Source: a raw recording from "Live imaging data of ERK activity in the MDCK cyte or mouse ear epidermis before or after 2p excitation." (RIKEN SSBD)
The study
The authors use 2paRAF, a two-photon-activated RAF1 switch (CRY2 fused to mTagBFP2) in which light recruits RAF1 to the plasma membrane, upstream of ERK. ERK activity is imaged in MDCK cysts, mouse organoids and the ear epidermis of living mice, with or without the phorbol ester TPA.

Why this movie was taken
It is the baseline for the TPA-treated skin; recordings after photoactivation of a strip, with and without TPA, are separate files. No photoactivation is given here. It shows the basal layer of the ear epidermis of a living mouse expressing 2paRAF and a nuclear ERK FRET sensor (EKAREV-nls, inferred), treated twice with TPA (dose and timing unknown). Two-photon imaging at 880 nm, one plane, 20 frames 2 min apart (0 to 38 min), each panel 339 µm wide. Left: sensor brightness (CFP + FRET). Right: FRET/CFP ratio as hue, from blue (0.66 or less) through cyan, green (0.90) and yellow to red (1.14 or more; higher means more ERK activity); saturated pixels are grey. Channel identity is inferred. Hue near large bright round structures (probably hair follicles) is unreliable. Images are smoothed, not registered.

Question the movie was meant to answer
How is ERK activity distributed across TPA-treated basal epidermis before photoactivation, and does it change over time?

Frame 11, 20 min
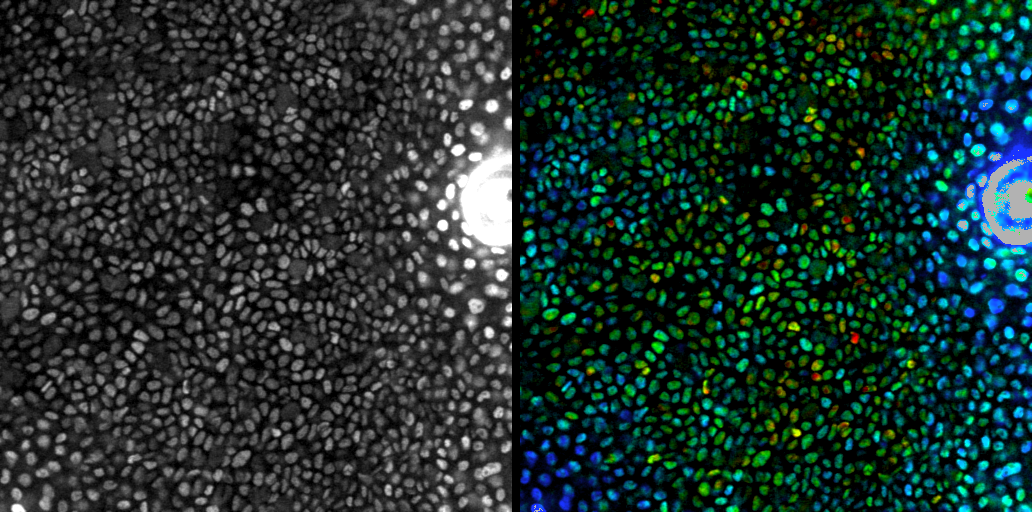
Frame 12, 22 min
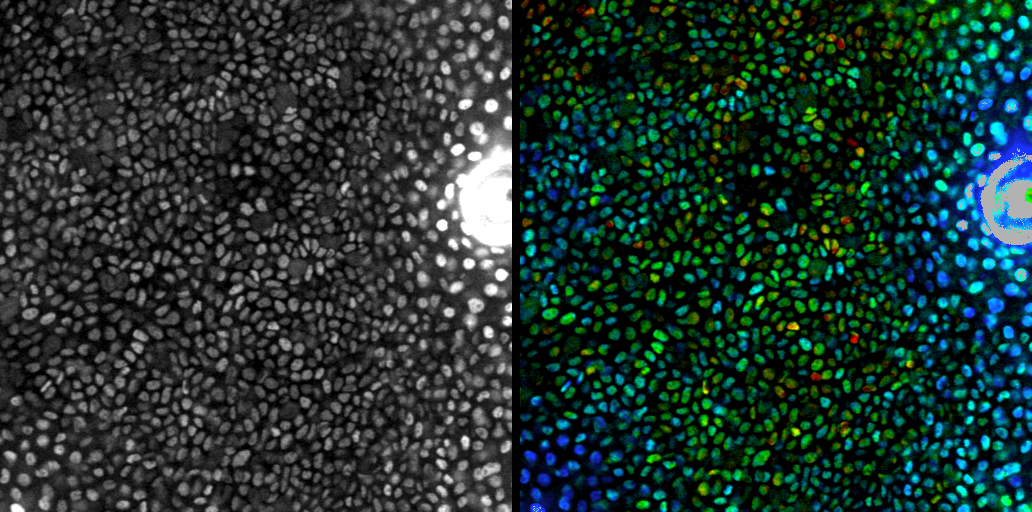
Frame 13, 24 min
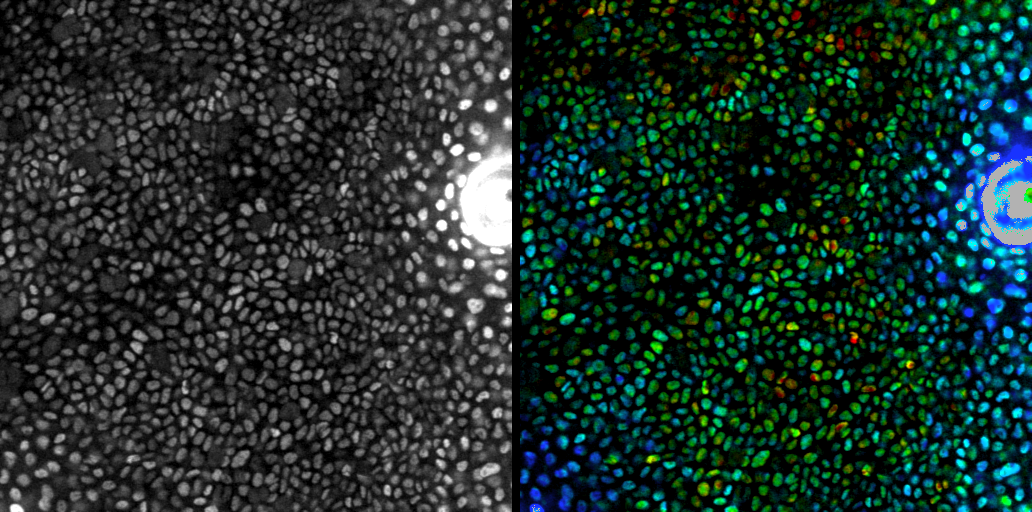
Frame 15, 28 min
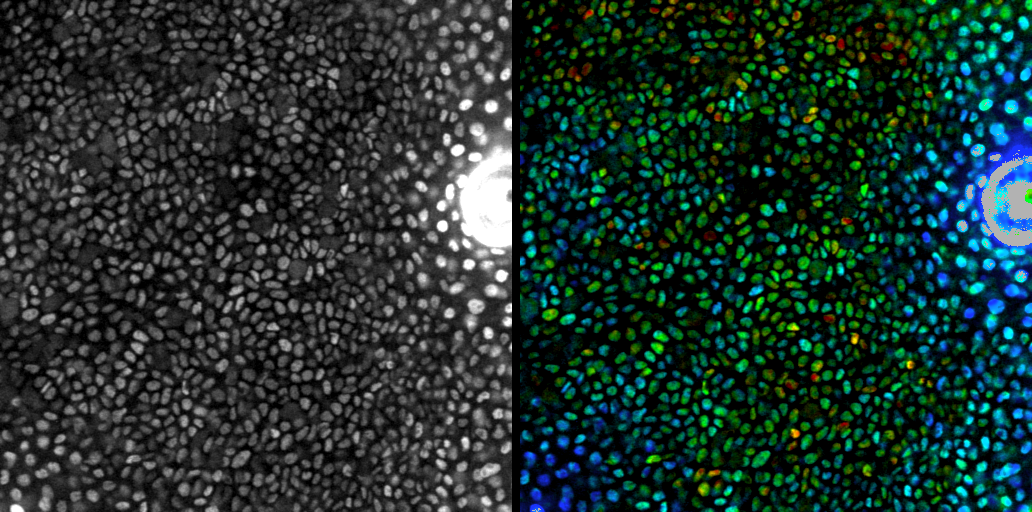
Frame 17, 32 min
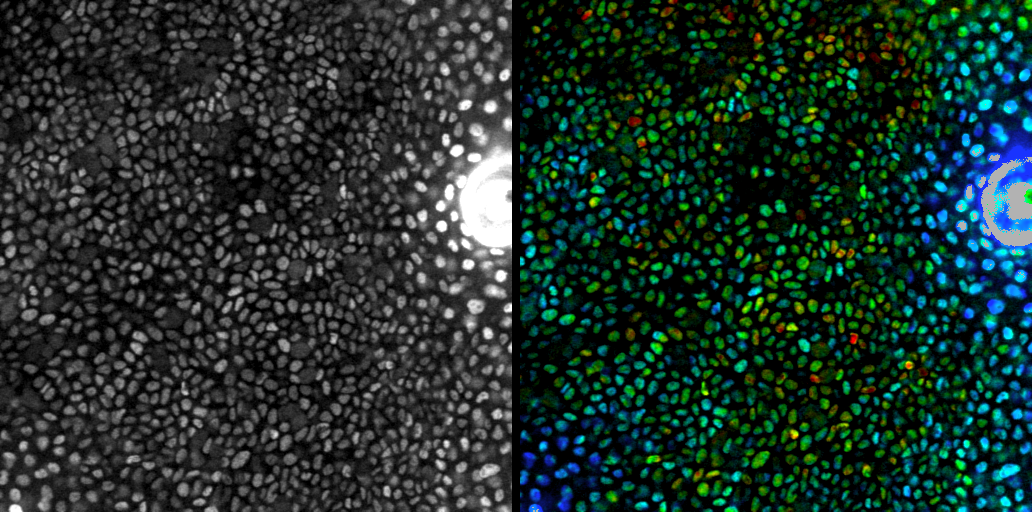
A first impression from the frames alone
A basal cell enters mitosis beside the upper-edge group just before that group's ERK burst starts. In the frames, an elongated nucleus widens at 20 min and is diffuse by 22 min, as in nuclear envelope breakdown. Next to it, one nucleus becomes very high at 22 min and several neighbours follow from 24 min. In general, ERK waves in epithelia can be triggered by EGFR ligand shedding, by stretch or by disturbance from a neighbour. My guess is that a rounding cell pulls on or signals to its neighbours and seeds a burst in TPA-primed tissue. That would reverse the usual reading, in which bursts drive division. Roughly twenty diffuse cells are present at a time, so one such pairing could easily be chance.

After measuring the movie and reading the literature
No sign that dividing cells trigger ERK bursts
In skin treated with the phorbol ester TPA, a basal cell enters mitosis near a local flare of ERK activity, but around 57 such mitosis-like events the nearest neighbours rose in 30 and did not in 27, as random places do, so the pairing is most likely coincidence.

First, what could not be tested: whether the dividing cell causes anything. That needs mitotic entry or EGFR/ADAM signalling blocked, and these files have no such arm. What could be tested, whether neighbours' ERK rises after mitotic entry, came out null.

The mitosis is real by morphology. The nucleus at x 345, y 80 swells at 20 min, becomes a smooth pale ellipse larger than the nucleus by 22 min, stays so for about 16 min while neighbours stay sharp, and looks two-lobed at 38 min. A flare nearby is real too: a band of nuclei above it rises from 0.92 to 1.00 between 18 and 26 min.

The link is weak in this case. The nucleus brightest at 22 min is 28 um away, and the three nearest tracked nuclei stay flat to 28 min. Of 30 responders, 7 rise before dispersal, 2 with it and 21 after; timing does not depend on distance (rho -0.01). In the reader's favour, most responders follow the dispersal, a ring of six at 12-18 um rises afterwards, and the rise at 20-45 um is matched by only 6% of random places at that time. That is a modest oddity in a case picked because it looked striking.

Across many events the link is absent. Around 57 hand-checked dispersals in two TPA movies of the same field, neighbours at 5-12 um rose in 30, at 12-20 um in 25, and the means match random places. The 84 uncurated candidates give the same answer. Shuffled times agree. The measurement does find neighbour rises around burst onsets. It limits a mean rise to about 0.008 at 5-12 um, but the second movie alone is too noisy to exclude a small one. A random place has a mitotic entry within 30 um in the preceding three frames 17% of the time. Untreated skin showed no dispersals, so cannot test the idea.

Best explanation: coincidence, in tissue where TPA makes both events common. Hiratsuka 2015 (PMC4337632) already reports that double TPA raises bursts and divisions, with bursts linked to G2/M progression. Known ERK-wave triggers include apoptotic cells (PMC11308913). The 2paRAF paper was not found.

Smoothing, hue read-back and one optical plane add noise and could blur a single-cell response; they are unlikely to create the dispersal. Choosing one excerpt from dozens of mitoses and bursts is enough to produce the apparent pairing. A seeding effect confined to rare mitoses is not excluded.

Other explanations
1. Mitotic entry seeds the burst (first reader): about 4%. For: 21 of 30 responders step after NEB; rise at 20-45 um in the top 6%; 12-18 um ring rises after frame 12. Against: 7 of 30 step before NEB, no distance order, no rise in the 3 nearest, 30 of 57 events up at 5-12 um (null).
2. A shared cause, an ERK-high or G2-rich patch favouring both: about 8% for this pairing. For: Hiratsuka 2015 finds division twice as frequent in SPREAD areas. Against or weak: neighbours' pre-NEB level only slightly above control (5-12 um: main 0.018 against 0.008 +/- 0.009, TPA-post 0.022 against 0.005 +/- 0.013; 12-20 um: 0.020 against 0.008 +/- 0.008, 0.025 against 0.006 +/- 0.011).
3. Focus drift mimicking NEB in this nucleus: under 5% (a separate question from 1-2). The pale body becomes larger than the nucleus and persists while neighbours stay sharp.
4. Fewer onsets after NEB: main, within 45 um, lags 0..3, 2.70 per event against 3.84 (lower tail about 0.025) and 4.14 (about 0.003); TPA-post 10.6 against 10.8 and 10.4. Not repeated; treated as multiple testing.

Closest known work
PMC4337632 (Hiratsuka 2015 eLife; passages opened), nearest. Same: mouse ear basal epidermis, ERK FRET, double TPA, bursts from a few cells spreading about 50 um at 1.5 um/min; bursts and divisions both rise after the second TPA dose; division twice as frequent in SPREAD areas; SPREADs linked to G2/M progression. Differs: the passages read give no test of neighbours' ERK aligned to individual mitotic entries. What is left as new is only that small null test on one field.
PMC11308913 (passages opened): apoptotic cells trigger radial ERK waves in MCF10A epithelium; trigger is a dying cell.
PMC9499537 (abstract only): apoptosis-induced ERK waves in human colon monolayers.
PMC7395546 (abstract only): ERK pulses in human epidermal stem cells.
No report of mitosis-triggered bursts found; the search covers titles and abstracts only.

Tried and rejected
A wave moving towards the mitotic cell: hinted at by row bands, not supported per nucleus (step frame against y, rho 0.23, p = 0.21). Plane-fit speeds of 13-15 um/min: slope noise. 'Fraction of events up' in a check: superseded by the counts in a check. Detector candidates: 33 of 43 kept in main and 24 of 41 in TPA-post by eye; results unchanged without curation. CDK1 cross-reaction of the sensor: searches gave no usable paper.

